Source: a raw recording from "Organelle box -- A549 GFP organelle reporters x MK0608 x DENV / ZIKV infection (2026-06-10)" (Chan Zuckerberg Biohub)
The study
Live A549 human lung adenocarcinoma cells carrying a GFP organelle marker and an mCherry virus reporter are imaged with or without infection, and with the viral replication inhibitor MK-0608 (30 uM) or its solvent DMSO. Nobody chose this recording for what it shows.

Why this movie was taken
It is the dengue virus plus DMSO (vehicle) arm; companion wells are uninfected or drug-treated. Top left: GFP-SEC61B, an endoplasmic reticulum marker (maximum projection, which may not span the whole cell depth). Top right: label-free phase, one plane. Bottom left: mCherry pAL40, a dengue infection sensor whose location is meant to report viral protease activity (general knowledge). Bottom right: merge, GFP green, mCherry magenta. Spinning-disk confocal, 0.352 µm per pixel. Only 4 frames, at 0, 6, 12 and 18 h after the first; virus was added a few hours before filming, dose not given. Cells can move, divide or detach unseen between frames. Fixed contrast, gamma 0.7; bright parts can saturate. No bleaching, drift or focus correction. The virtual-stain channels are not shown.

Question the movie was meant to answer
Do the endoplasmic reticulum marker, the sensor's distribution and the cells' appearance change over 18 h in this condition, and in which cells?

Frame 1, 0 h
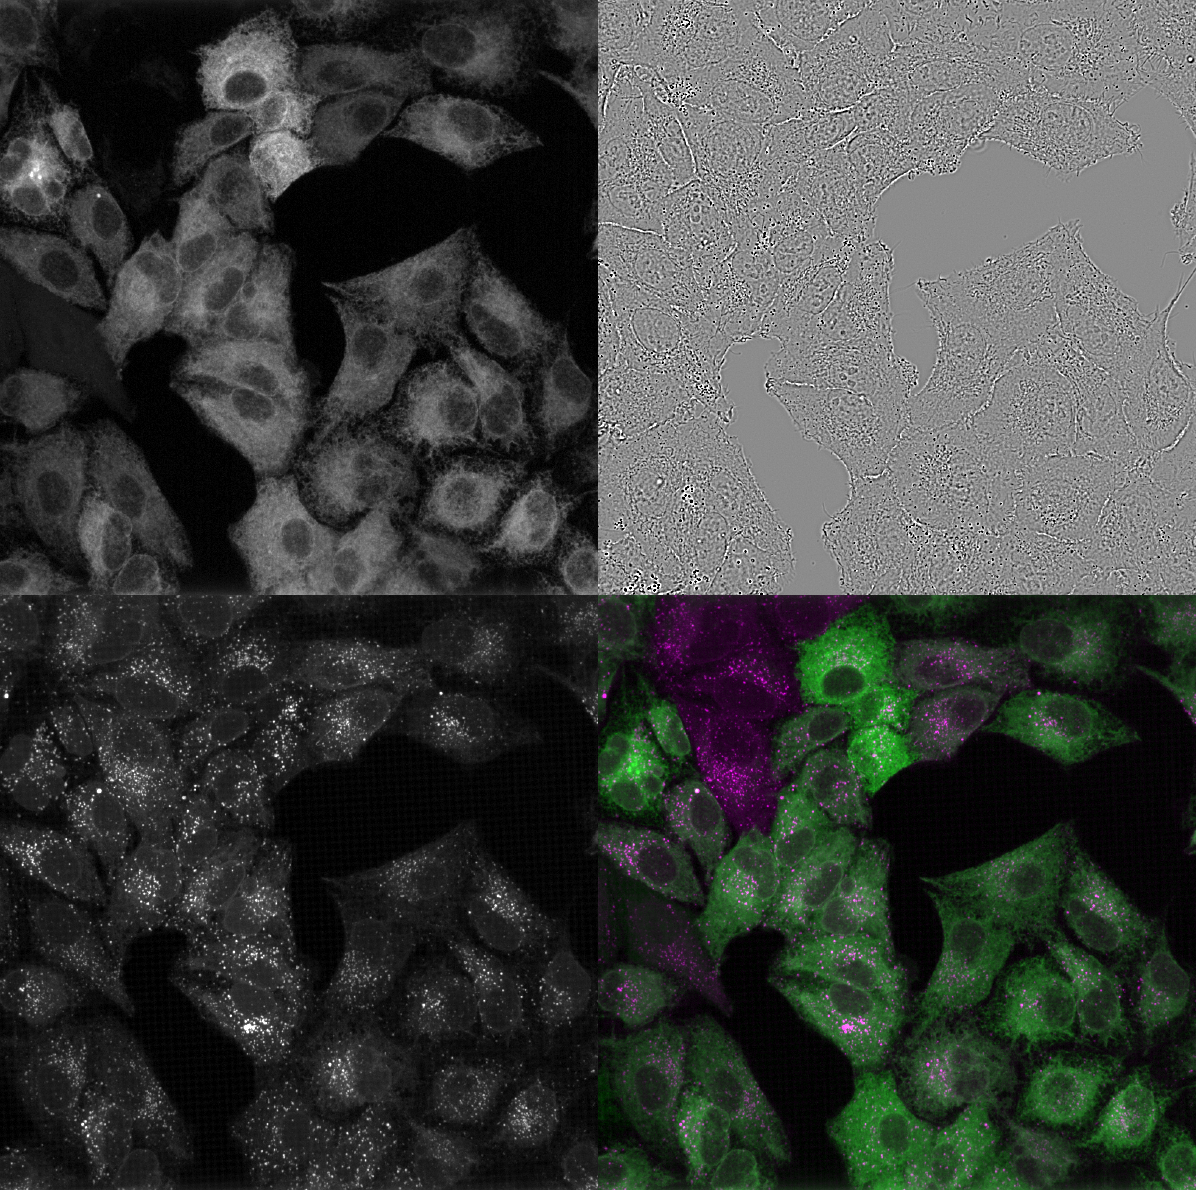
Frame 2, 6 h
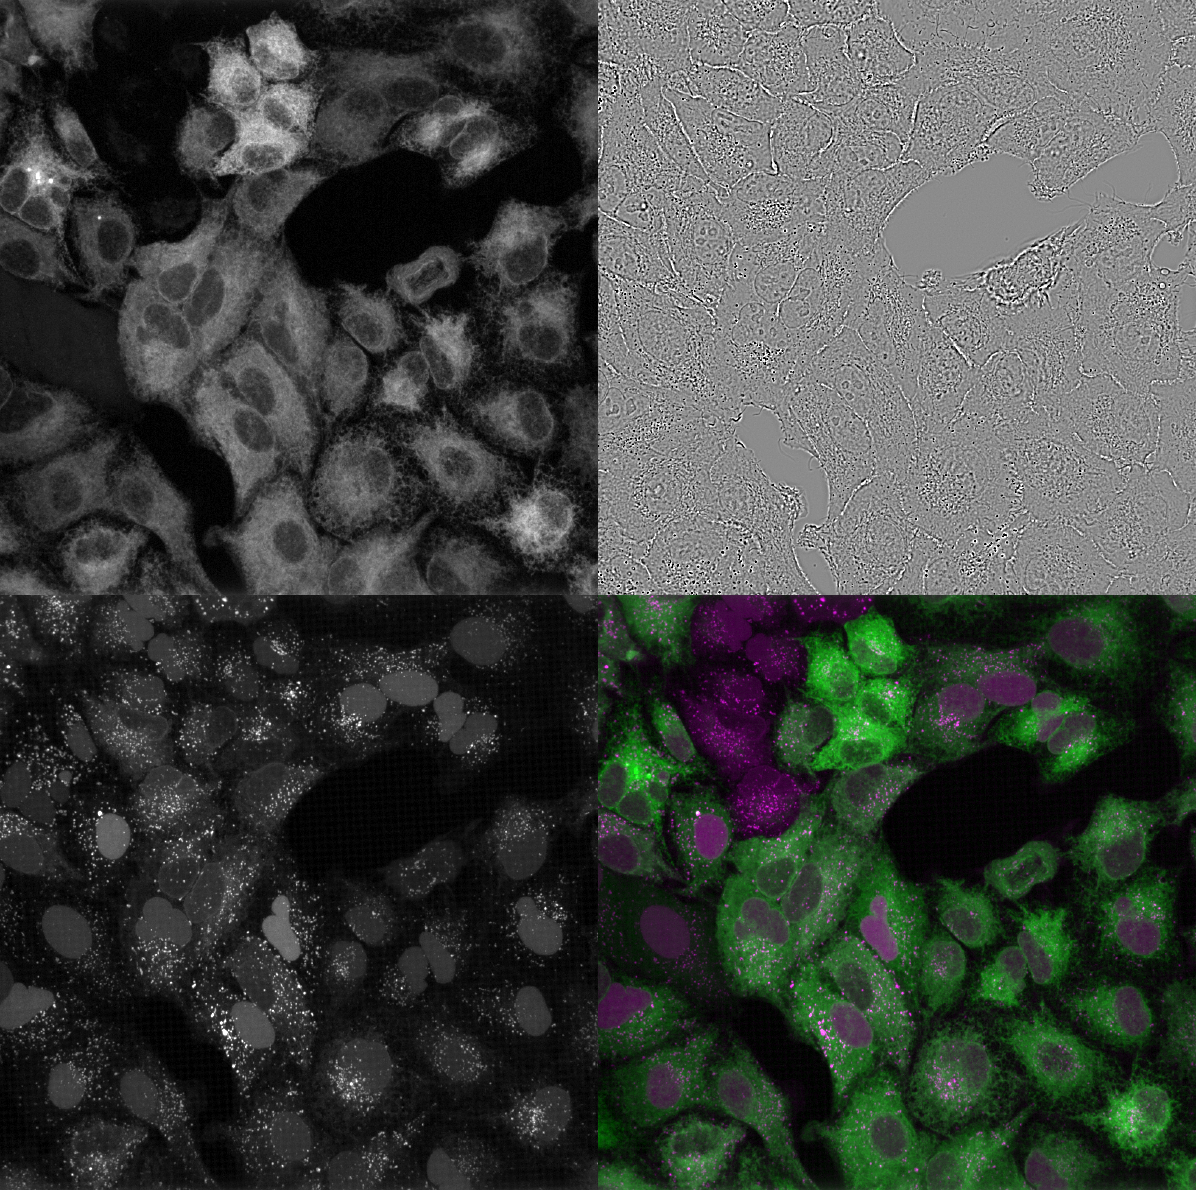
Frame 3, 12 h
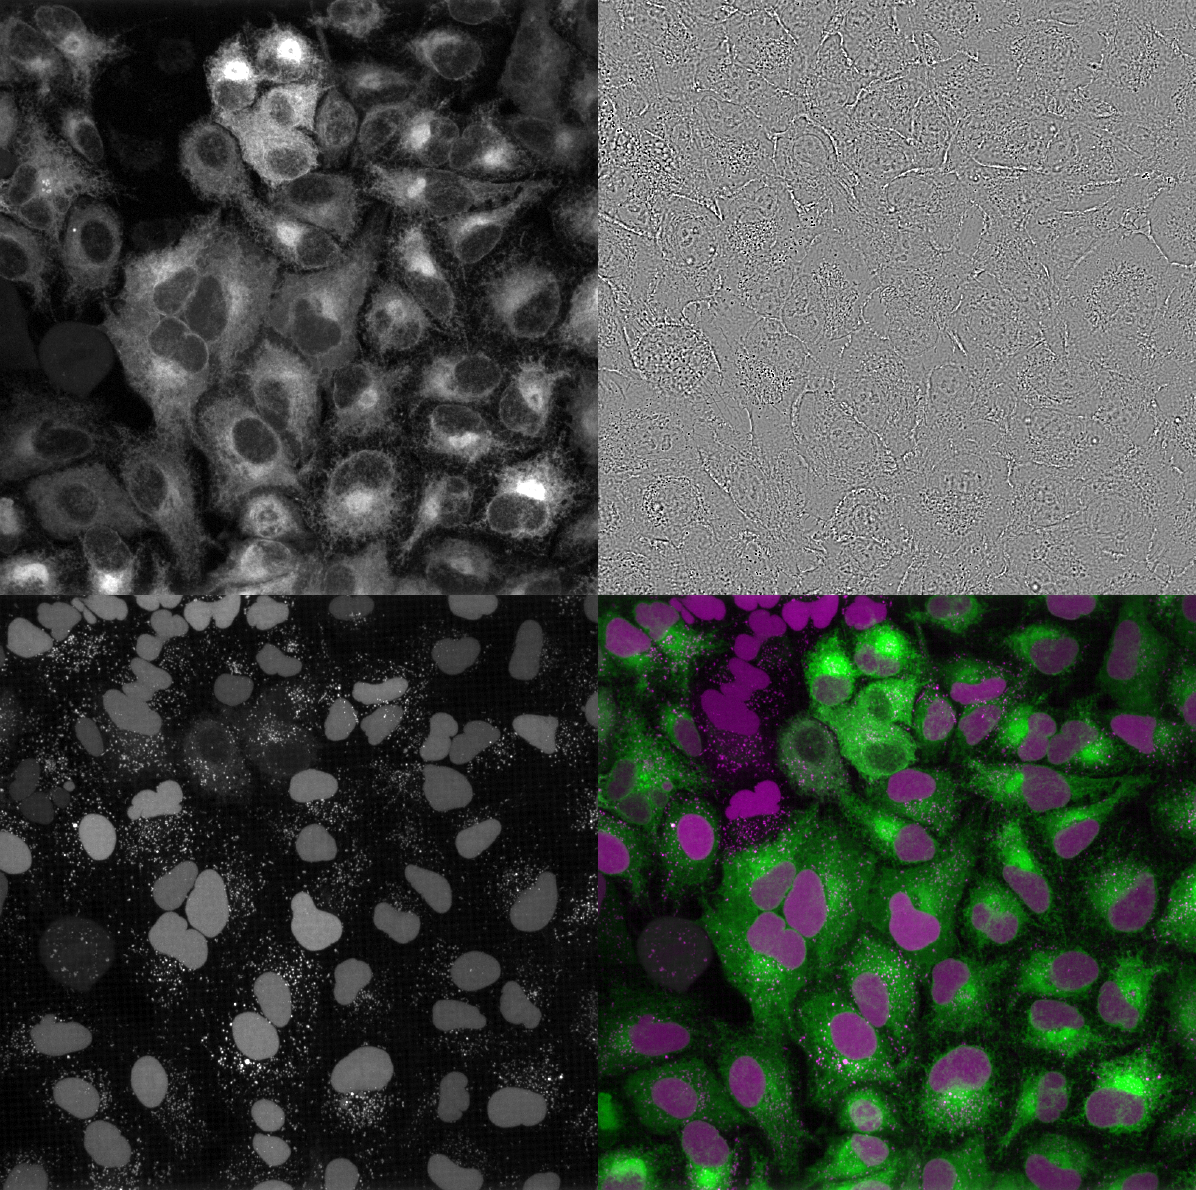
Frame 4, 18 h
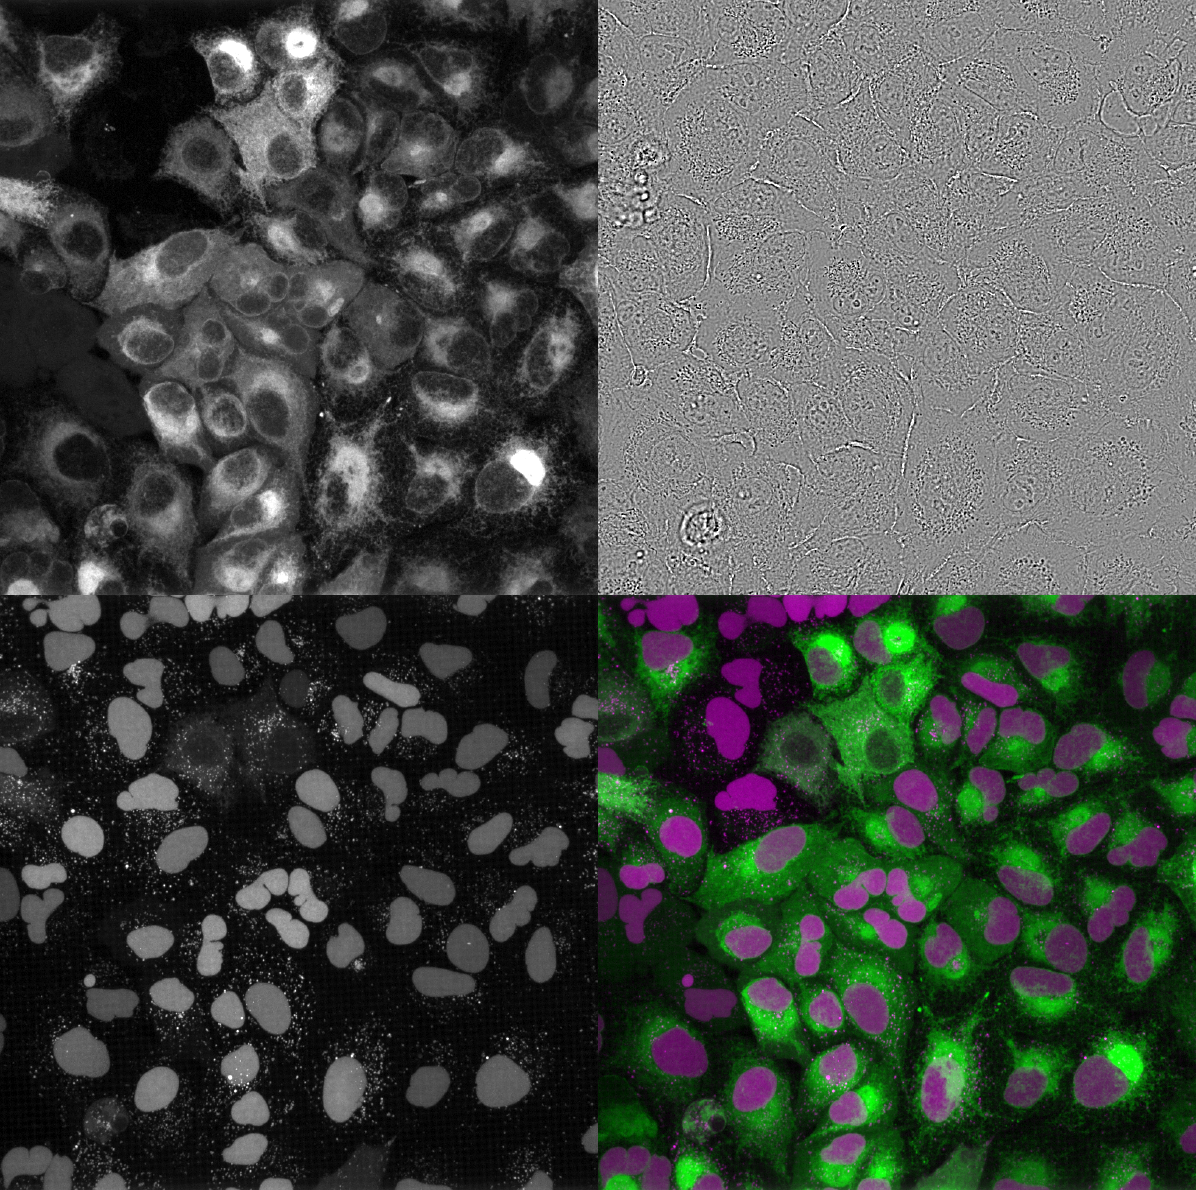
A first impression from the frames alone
Neighbouring cells keep the unreleased sensor pattern and spread ER when almost all other cells have converted. Frames show two cells, one bright and one dim in GFP, with dark nuclei, cytoplasmic mCherry and spread ER at 12 and 18 h. Sensor-filled nuclei lie on several sides, and a third bright cell shows only a slight nuclear excess by 18 h. The dim cell argues against GFP level alone as the cause. Inference: the cells may share a lineage or local interferon protection, carry poorly cleaved sensor, have escaped virus, or simply be late. The two upper cells of the same bright cluster did convert, so a purely clonal resistance would have to be incomplete.

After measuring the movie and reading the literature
Two touching cells lag behind the dengue wave
When nearly every cell in a dengue-infected field has moved its infection sensor into the nucleus, two touching cells have not done so by the last frame; a few such cells occur in every field of the well and 2 of 8 followed switched later, so these are most simply cells the virus missed or reached late.

What cannot be settled comes first: no stain for virus or interferon response, no cleavage test and no time after 18 h exist, so the cause of the holdout is untested.

What is seen: in this dengue field most cells cut their sensor between 6 and 12 h; mCherry fills the nucleus and ER often gathers beside it. Two touching cells of about 70 do neither by 18 h. Nucleus-to-cytoplasm mCherry is 0.83 in the dim cell and 0.95 in the bright one, against 12-17 in two converted bright cells above. One 12 h value for the dim cell was 1.27; better-placed patches gave 0.69. Dark nuclei lie within haze and few pixels saturate, so depth and display are unlikely causes.

The third bright cell, touching them, looked the same at 12 h (1.00) and was converting by 18 h (2.24). A further candidate holdout lies on the left edge, so the pair may not be the only ones.

I followed 8 interior holdouts from 12 h by hand in three fields of the well. Two of 8 switched by 18 h, one of them already partly nuclear; 6 of 8 did not. This shows that some are late, but it counts against all of them being slightly delayed. Cells missed by the first round fit best. All three other fields of the well contain unreleased cells, one only at its edge. In the one uninfected field opened no cell visibly converted, and the one drug-treated field kept more unreleased cells (by eye).

GFP level alone is not the cause: dim and bright both hold out and bright cells convert. Shared lineage is unlikely here, because the two are separate at 0 h and differ about 2.3-fold in GFP. In C1_13 one unreleased cell appears to become two holdouts, so division may create some touching pairs (inferred); ratios there are above 1 because puncta cover the nuclei. Closeness gave P 0.046 and 0.042, post hoc and in one well; with the edge candidates the main field gives 0.131 to 0.244. Local protection is therefore not supported, nor excluded. Spread ER does not exclude a bad sensor, since the converting third cell also has it.

FlavER, a similar reporter, translocates from about 8 h, half maximum near 14 h on average, and perinuclear ER concentration is published for Zika. Late or missed cells are expected in such infections (established knowledge). The observation stands; what is left as new is small: a few touching holdouts in A549 cells.

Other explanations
1. Local interferon or another antiviral state (about 15%, untested). For: the pair touch; P of two holdouts this close is 0.046, and 0.042 in C1_13; 6 of 8 holdouts persist. Against: adding the left-edge candidate gives P 0.131, and both edge candidates 0.244; converted cells lie on several sides; the touching third cell converted.
2. Shared lineage or clonal resistance (about 5% for this pair). Against: dim and bright are separate at 0 h and differ about 2.3-fold in GFP (174 vs 397); the three other bright cells converted. For, elsewhere: in C1_13 one unreleased cell at 6 h appears to become two touching holdouts at 12 h (division not seen).
3. Poorly cleavable sensor (about 14%, untested). For: nothing direct. Against, weakly: their ER is also spread (GFP peak/cytoplasm 1.36 and 1.46 at 18 h), but the converting third cell has the same 1.46, so ER does not separate the cases.
4. Depth, saturation or display (about 1%).

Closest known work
Nearest, opened in passages: PMC9640912. FlavER, an ER-anchored NLS dengue protease reporter in U2OS cells, MOI 10, every 20 min; translocation from about 8 h, half maximum near 14 h on average, correlated with perinuclear ER signal. Same: sensor principle, timing scale, ER link. Different: cell line and reporter; the passages read do not describe neighbouring holdouts. Left as new: only that a few touching cells hold out in A549.
PMC10754076, opened in passages: Zika virus concentrates ER in perinuclear compartments; uninfected cells keep continuous networks. Same: spread versus collapsed ER. Different: virus; no holdouts in passages read.
Abstract openings only, not opened: PMC5850402, fluorescent cell system for Zika in real time; PMC6570482, HSV-1 single-cell heterogeneity; PMC6299096, similar sister-cell fates under cisplatin.

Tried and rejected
Automatic GFP-dark nuclei found only 4-8 objects per frame and included non-nuclear holes, rejected. A Delaunay test called the touching main pair non-adjacent (random P 0.062; C1_13 adjacent, P 0.184); replaced by a distance permutation, repeated with edge candidates. Rings include neighbours and background (dim cell at 6 h 2.27 with a misplaced centre). For C1_13 pair A and B, ratios above 1 (1.92-2.21; 1.30-1.74 re-placed) go against 'unreleased'; puncta overlie the nuclei, and the cytoplasm remains bright (71-89), so the call rests on the image. C1_6 cell D 1.07. Unopened: both uninfected MK-0608 fields, a second uninfected DMSO field, a second drug-plus-dengue field. Searches 14, 15, 20, 21, 23 gave nothing closer.

